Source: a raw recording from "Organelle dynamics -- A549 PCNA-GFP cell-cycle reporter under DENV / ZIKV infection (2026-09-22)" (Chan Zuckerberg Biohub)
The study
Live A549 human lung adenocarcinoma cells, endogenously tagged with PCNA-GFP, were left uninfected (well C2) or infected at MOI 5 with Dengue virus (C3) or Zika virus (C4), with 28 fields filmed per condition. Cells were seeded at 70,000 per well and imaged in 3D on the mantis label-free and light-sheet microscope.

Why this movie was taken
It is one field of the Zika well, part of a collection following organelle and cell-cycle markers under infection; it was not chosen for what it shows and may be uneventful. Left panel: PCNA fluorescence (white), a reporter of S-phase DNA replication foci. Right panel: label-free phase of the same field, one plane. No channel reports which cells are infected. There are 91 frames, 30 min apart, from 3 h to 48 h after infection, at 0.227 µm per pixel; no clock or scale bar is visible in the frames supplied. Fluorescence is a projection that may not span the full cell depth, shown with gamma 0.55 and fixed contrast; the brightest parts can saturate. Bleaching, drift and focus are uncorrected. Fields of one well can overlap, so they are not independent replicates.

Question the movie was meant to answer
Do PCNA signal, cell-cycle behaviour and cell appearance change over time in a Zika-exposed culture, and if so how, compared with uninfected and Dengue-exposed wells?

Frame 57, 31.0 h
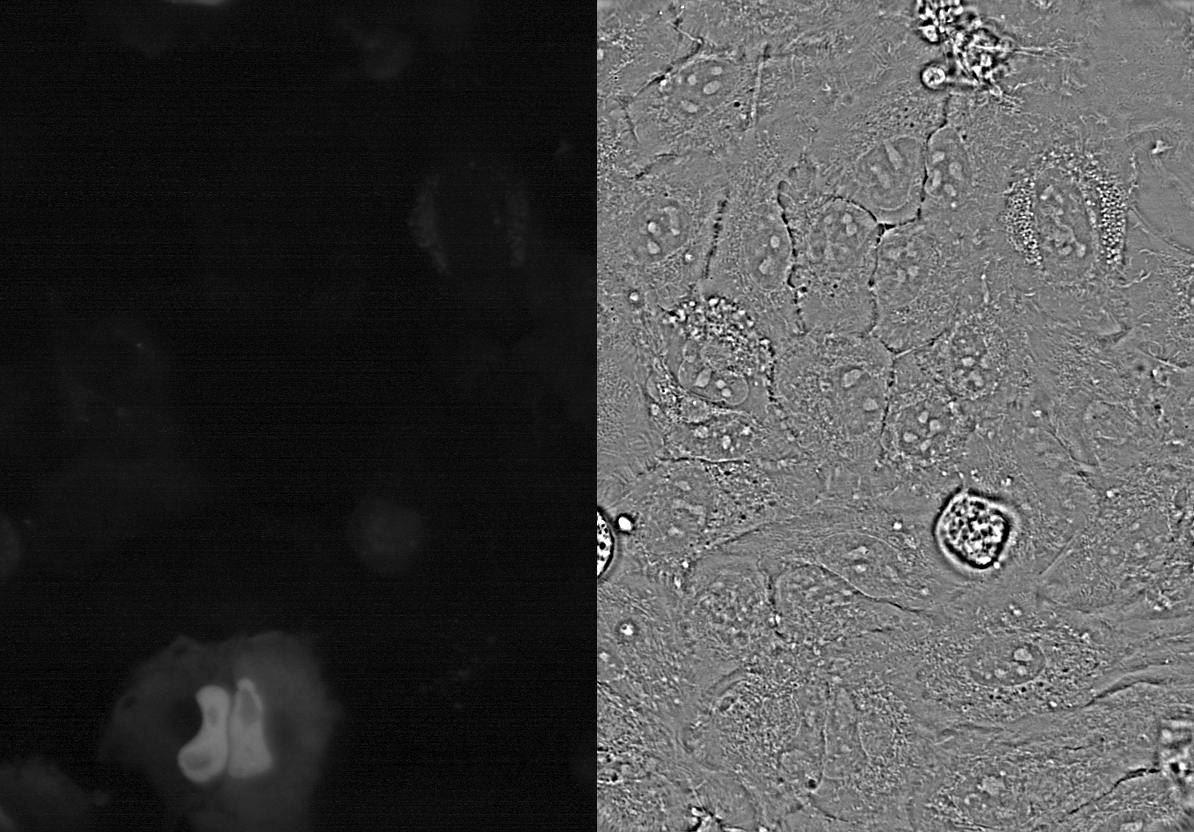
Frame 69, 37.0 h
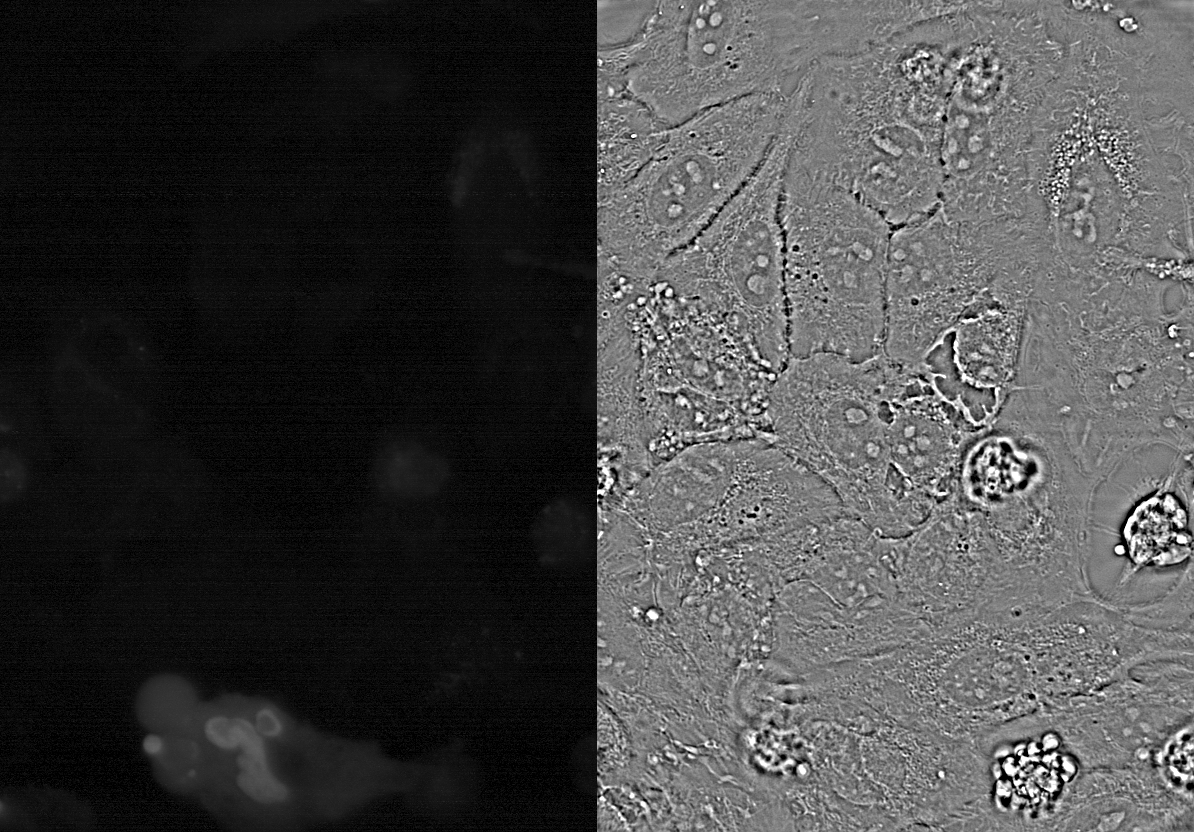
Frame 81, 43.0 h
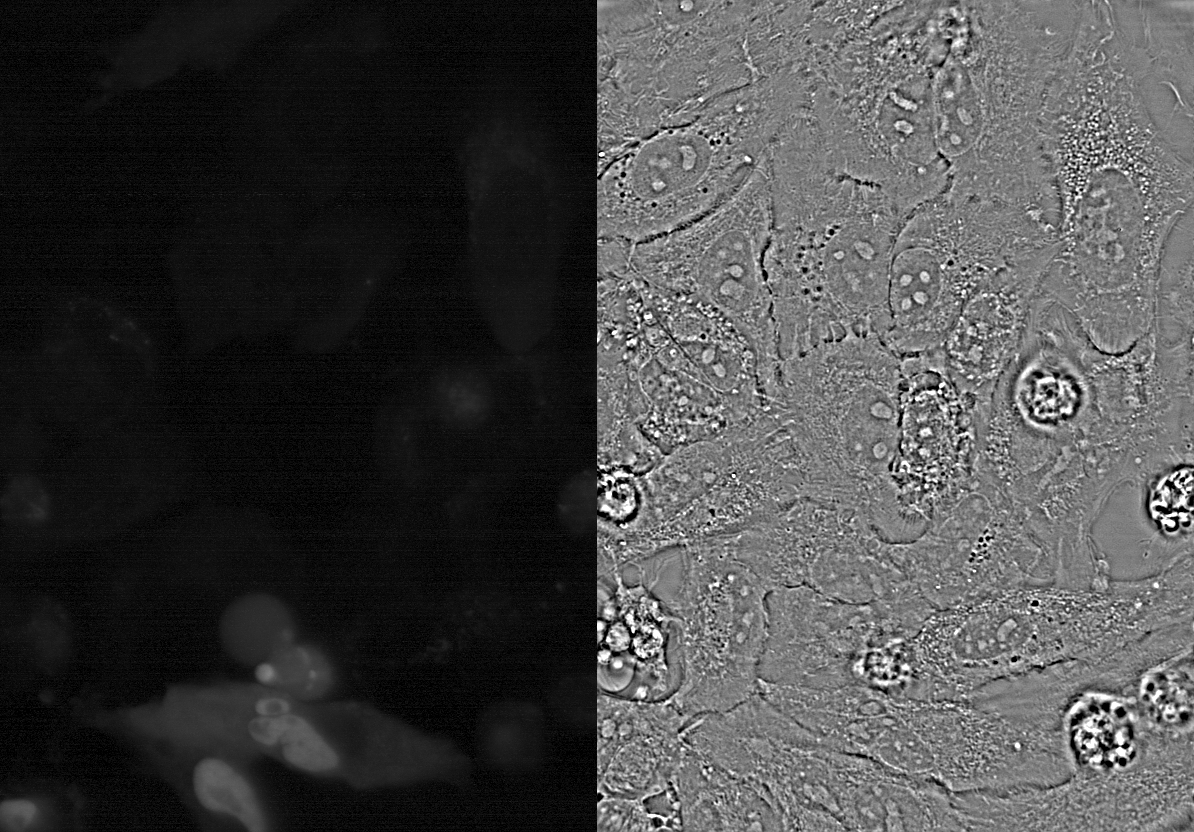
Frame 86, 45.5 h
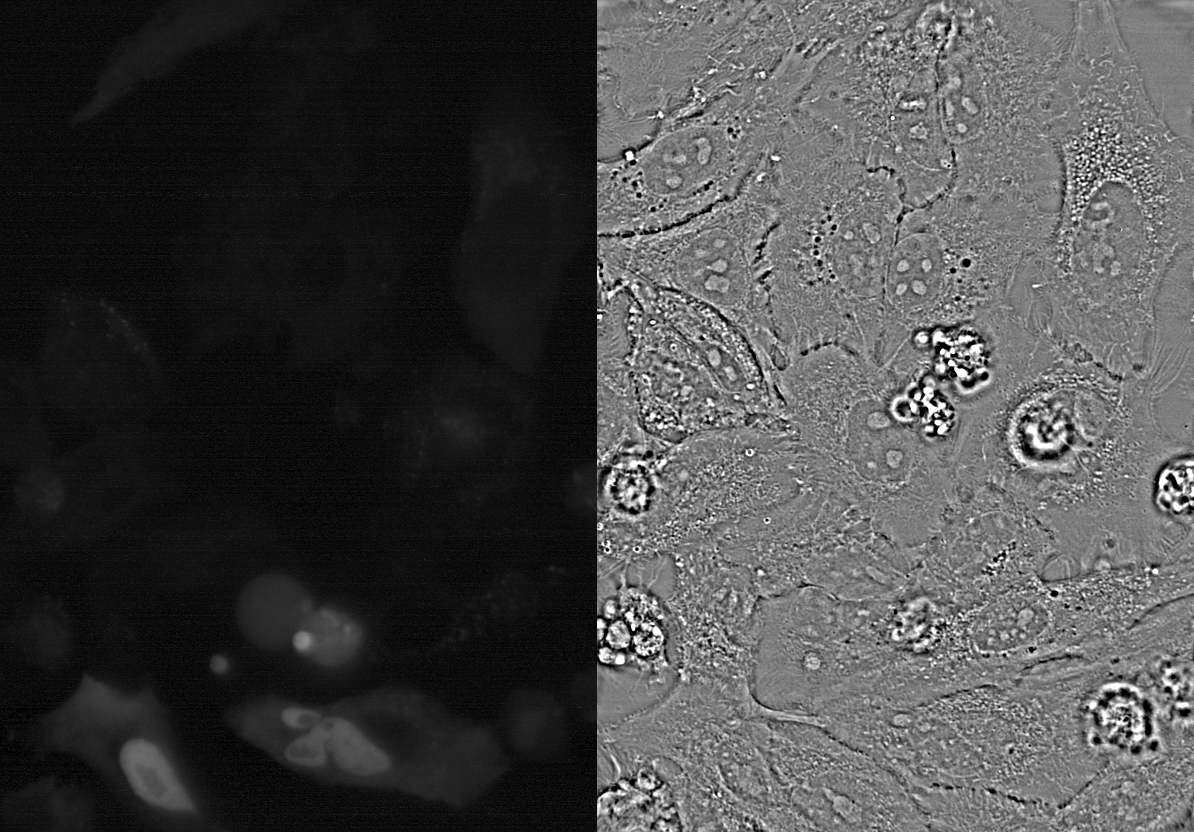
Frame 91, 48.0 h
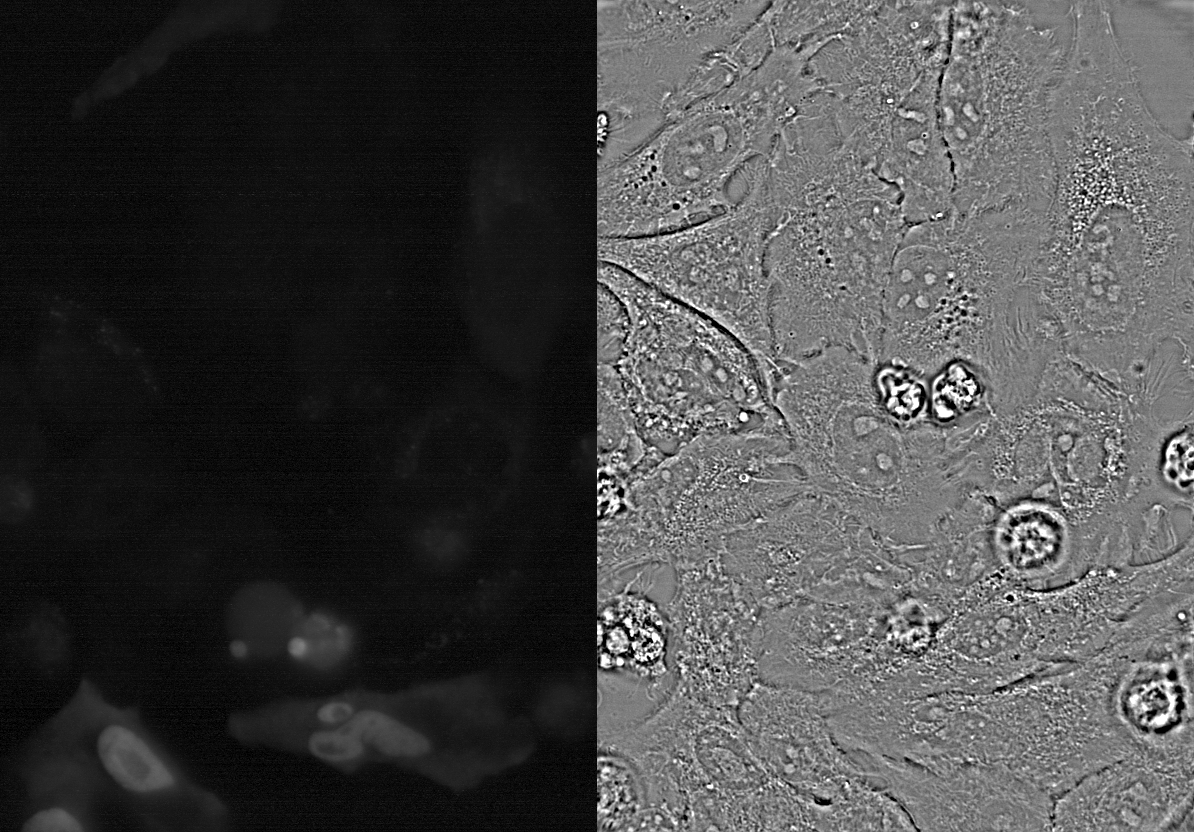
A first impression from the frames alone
An interphase nucleus becomes lobed and gives rise to a ring-shaped PCNA body without a visible mitosis. Seen: this cell was born at about 11.5 h with a compact nucleus. From about 31 h its nucleus has a hollowed or hooked end, by 35 h there is a lobe with a ring-shaped body, and both persist to 48 h with no intervening division and no foci. Inference: the deformation arose in interphase, so a missegregation micronucleus is not the simplest explanation. Nuclear budding from mechanical load or a weak lamina, or a lobe wrapped around an organelle, would fit. An engulfed fragment of the neighbour that died by 33 h is an alternative, but the hollow end is already visible before that death.

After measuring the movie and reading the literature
A resting nucleus buds off a hollow lobe
In one cell of a Zika-exposed culture, the nucleus bent and budded off a hollow lobe about a day after the cell was born and without dividing again, but it is not known whether the cell was infected or whether the lobe fully detached, and uninfected cells also showed buds, earlier after division.

What could not be tested comes first. Nothing here reports infection, DNA, lamin or nucleolus, and fluorescence is a projection, so detachment and cause remain open. The count is one cell.

The first reader's observation holds, with tighter timing. The cell is born at frame 18 (11.5 h) with a compact nucleus (solidity 0.98 to 16.5 h). From about 22 h the nucleus tapers and turns concave while a neighbour's nucleus is pressed against its other side. Its tip looks hollow by 26-30 h, a knob appears at 30.5 h, and a hook at 31.5-32.5 h. The neighbour dies at 33 h. The tip is then drawn out into a two-holed lobe, narrows at 35 h, looks separate at 35.5 h, and stays in the same cell as a ring to 48 h. No division or replication foci appear in the frames viewed.

An engulfed fragment is very unlikely: the hook comes first and the ring is continuous with the nucleus at frames 63-65. Brightness does not help, as debris spans the nuclear value. A micronucleus from the division is also unlikely, as none was seen for 19 h. Projection could make a folded nucleus or a ring still tied by a thin bridge look like this. The saddle falls from 0.90 to 0.48 of the dimmer peak but never to background, and rises again from frame 68.

The hole may be a nucleolus. Signal relative to rim matches nucleoli at frames 66-67 but is darker at 80 and 89, while phase is similar. A trapped organelle remains possible.

A round granular zone fits the concavity, and PCNA-GFP there is about 10% lower than farther out at 22.5 h and 20-35% lower by 27-32 h (single rows, no control measured). Published Zika compartments sit beside bean-shaped nuclei by 24 h and on one side of the nucleus in A549 cells. That fits, but this zone's identity is inferred. Of two bent nuclei here, one budded; the other died first.

Specificity is weak. A detached ring was seen in none of five other movies. One of two other Zika fields shows lobes and a bead that rejoined. One of two uninfected fields has a hooked nucleus with a bud within 6 h of division. The dengue field shows no clear case in a coarse look. Budding is therefore not Zika-specific.

Interphase budding into micronuclei is already filmed (see also), and bean-shaped Zika nuclei are known. What is left is a single filmed case of a late bud in a bent nucleus: a new case of a known kind.

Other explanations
1. Engulfed fragment of the dead neighbour (4%): against, hook at 58-60 precedes death at 61 and the ring is continuous with the nucleus at 63-65; for, debris lies close by, and brightness cannot tell them apart.
2. Micronucleus from the division at 11.5 h (4%): against, no extra body in the frames viewed for 19 h; a body hidden over the nucleus in projection is not excluded.
3. Bridge or out-of-plane sheet still joins ring and nucleus (50%): for, saddle never reaches background and rises again from frame 68; against, a visible gap at 66-67 and 87-89. The 3D stack would decide; not available.
4. Lobe wrapped around an organelle or vacuole (30%): for, hole darker than nucleoli at frames 80 and 89; against, ratio at 66-67 and phase value resemble nucleoli, and a nucleolus filled this tip earlier.
5. Ordinary A549 nuclear instability or crowding, unrelated to Zika (50% as main cause): for, a bud in 1 of 2 uninfected movies and a neighbour pressed against this nucleus for hours; against, control buds followed division by hours, this one by 19 h.
6. Pre-apoptotic change: against, cell still alive at 48 h, 12 h or more after budding.

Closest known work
Nearest for the process: PMC3206950 (opened, passages): time-lapse of interphase nuclear budding giving micronuclei in COLO 320DM cells, tied to cytoplasmic blebs and lamin B1 loss, within minutes; same kind of outcome, different trigger and speed. PMC2851613 (opened, passages): HeLa time-lapse, nuclear buds form from bridges or during interphase.
Nearest for the bent nucleus: PMC8699624 (opened, passages): Zika in SNB-19 cells makes one large compartment beside the nucleus by 24 h, with the nucleus typically a concave bean shape; no bud or ring in the passages read. PMC13517270 (opened, passages): Zika compartment at the nuclear periphery, around the centrosome. PMC13288479 (opened, passages): in A549 cells Zika replication vesicles cluster on one side of the nucleus.
PMC10766649 (not opened, abstract): SUN2 links cytoskeleton to nucleus in flavivirus infection.
Left as new: one filmed case of a late bud in a bent nucleus in a Zika-exposed well.

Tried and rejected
Integrated nuclear signal before and after budding failed as a conservation test: masks merge with the neighbour or omit the nucleolus. Debris brightness does not discriminate. Automatic search for the dark zone's minimum at frames 62-71 landed outside the cell. The first bridge test had misplaced seeds from about frame 68 and was replaced by peak-seeded saddles, whose result is equivocal. Phase stills at frame 55 or 60 did not allow a count of perinuclear zones by well. Three searches gave nothing closer.

